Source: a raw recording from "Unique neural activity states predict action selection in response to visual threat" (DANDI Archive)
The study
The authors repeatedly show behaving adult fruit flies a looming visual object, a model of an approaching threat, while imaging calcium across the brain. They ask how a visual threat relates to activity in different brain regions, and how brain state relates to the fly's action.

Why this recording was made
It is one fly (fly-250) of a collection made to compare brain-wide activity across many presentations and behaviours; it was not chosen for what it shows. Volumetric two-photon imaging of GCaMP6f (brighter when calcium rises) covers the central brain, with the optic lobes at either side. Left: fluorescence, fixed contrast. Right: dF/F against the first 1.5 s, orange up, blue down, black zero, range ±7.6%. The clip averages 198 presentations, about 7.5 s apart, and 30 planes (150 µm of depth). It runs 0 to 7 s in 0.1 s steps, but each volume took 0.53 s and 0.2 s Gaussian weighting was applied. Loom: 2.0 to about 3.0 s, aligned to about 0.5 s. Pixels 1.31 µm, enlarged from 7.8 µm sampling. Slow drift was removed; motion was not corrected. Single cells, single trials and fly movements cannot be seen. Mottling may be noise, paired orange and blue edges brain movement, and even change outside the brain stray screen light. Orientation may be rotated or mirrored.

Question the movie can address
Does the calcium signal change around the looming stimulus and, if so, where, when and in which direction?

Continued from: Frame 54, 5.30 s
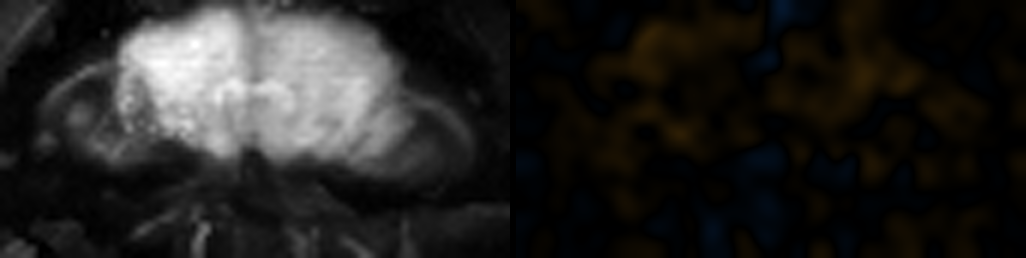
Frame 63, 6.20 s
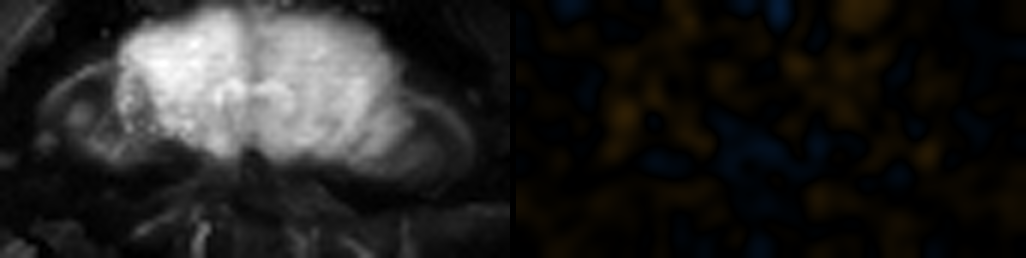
The central brain has essentially returned to its pre-loom state about 3 s after the expansion ended. The weak elevation that still linked the outer parts of both hemispheres at 5.3 s thins and fragments, and by 6.2 s its remnants are no stronger than patches outside the brain. Near the former focus these remnants change shape rather than fading in place, so noise now explains them better than lingering arousal or walking-related input.

The one clear change is a brief dip at the midline margin facing the dim tissue. It grows after 5.3 s to nearly 1% below baseline at 6.0 s, then recovers by about half at its centre by 6.2 s as a fainter dip spreads along the margin. It overlaps part of the area that held the later rise, so reduced firing or a small undershoot is possible. However, it continues into tissue beyond the brain, and the opposite midline edge also stays negative, so slight movement, perhaps in depth, is more likely.

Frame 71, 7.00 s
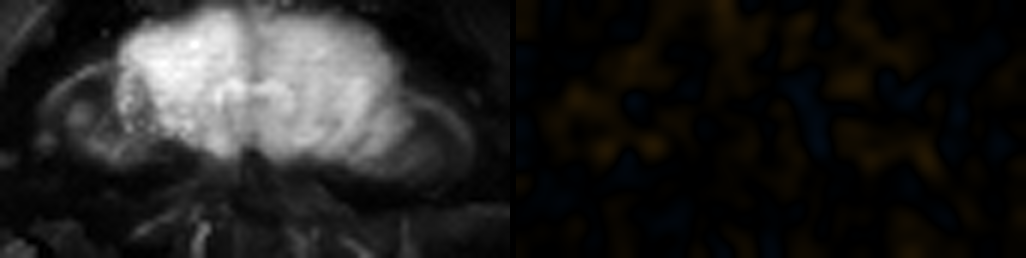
The central brain remains at its pre-loom level to the end of the clip, about 4 s after the expansion ended, with no second or rebound response. The negative patch along the midline margin breaks up by about 6.5 s and is largely gone by 7.0 s, a brief fluctuation that is more likely noise or slight movement than lasting suppression.

A narrow negative strip beside the arch in the dimmer hemisphere lasts from about 6.5 s, but it is no stronger than other mottling and has a weak positive neighbour, so it is not convincing inhibition. Faint positive patches near the former focus reshape rather than recover the response pattern.

Across this average, the loom raised calcium strongly but unequally in the lateral brain and more weakly elsewhere, and a separate, later rise followed along the midline margin. All of it cleared before the next baseline period, so little carryover is visible. Whether vision, arousal or movement drove the later and slower parts remains unresolved.

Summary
In other work on flies, optic-lobe neurons detect looming edges and drive escape circuits through the lateral central brain, while arousal and movement engage wider networks. Here, averaged calcium stayed near baseline until a weak, ambiguous rise at 1.5 to 1.8 s. As the loom expanded, a coherent rise filled the brighter hemisphere and crossed the midline by 2.4 s, reaching the outer part of the dimmer hemisphere from about 2.6 s. It then concentrated in the outer part of the brighter hemisphere, peaking near 10% dF/F at 3.0 to 3.1 s, beyond the 7.6% display limit. Patches at the neighbouring optic-lobe border, within that lobe and at the opposite hemisphere's outer edge rose too, peaking at 3.1 to 3.2 s.

After the loom, these lateral populations cleared calcium quickly, at close to the indicator's expected rate, so their input probably ended soon after it. The margin near the midline sagged, then rose again from 3.4 s to a second peak of about 3% at 4.0 s, and faded. The inner brain was near baseline by 5.3 s and the whole brain by 6.2 s, with no convincing rebound.

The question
The movie answers this clearly for whether and in which direction, but partly for where and when. Calcium rises around the loom: 0.00 s shows only noise, 2.70 s a brain-shaped increase and 3.30 s a strong bilateral one, while 7.00 s is back to baseline. The strongest change is in the lateral central brain, unequal between sides; 4.10 s shows the later midline-margin component. No decrease is convincing. Four other flies of the collection share the lateral, loom-timed peaks at 3.0 to 3.1 s, but not this fly's slow, brain-wide elevation.

The depth average prevents naming neuropils, and 0.53 s volumes, smoothing and 0.5 s alignment prevent ordering regions or fixing the onset. Vision, arousal and motor activity cannot be separated. Stray screen light falls during the loom, but is worth only about half a per cent in the bright central brain. Slight brain movement could contribute at edges.

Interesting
1. The lateral response is lopsided. One eye may have been driven more, or the hemispheres may differ in state or optical background. Among the four other flies, one is nearly symmetric and the rest favour one side, in two of them the dimmer hemisphere, so brightness alone does not set the side. I am confident of the asymmetry, not its cause. Presenting looms to each side, and imaging a calcium-insensitive fluorophore alongside, would test this.

2. The midline margin rises a second time, about a second after the lateral peak, while lateral populations clear. This could separate visual drive from later arousal or motor activity. I am moderately confident of two time courses; sideways shifts look too small to make the margin's rise, but movement in depth is not excluded. Faster, motion-corrected imaging, with trials sorted by walking, would help.

3. The lateral focus climbs steeply until the loom's end, then falls sharply. It may receive input tuned to late expansion, but indicator accumulation could look similar. My confidence is low, because the indicator, smoothing and alignment blur the timing of its input. Varying loom speed and final size, with dimming and receding controls, while silencing LC4 or LPLC2, would test whether expansion drives it.

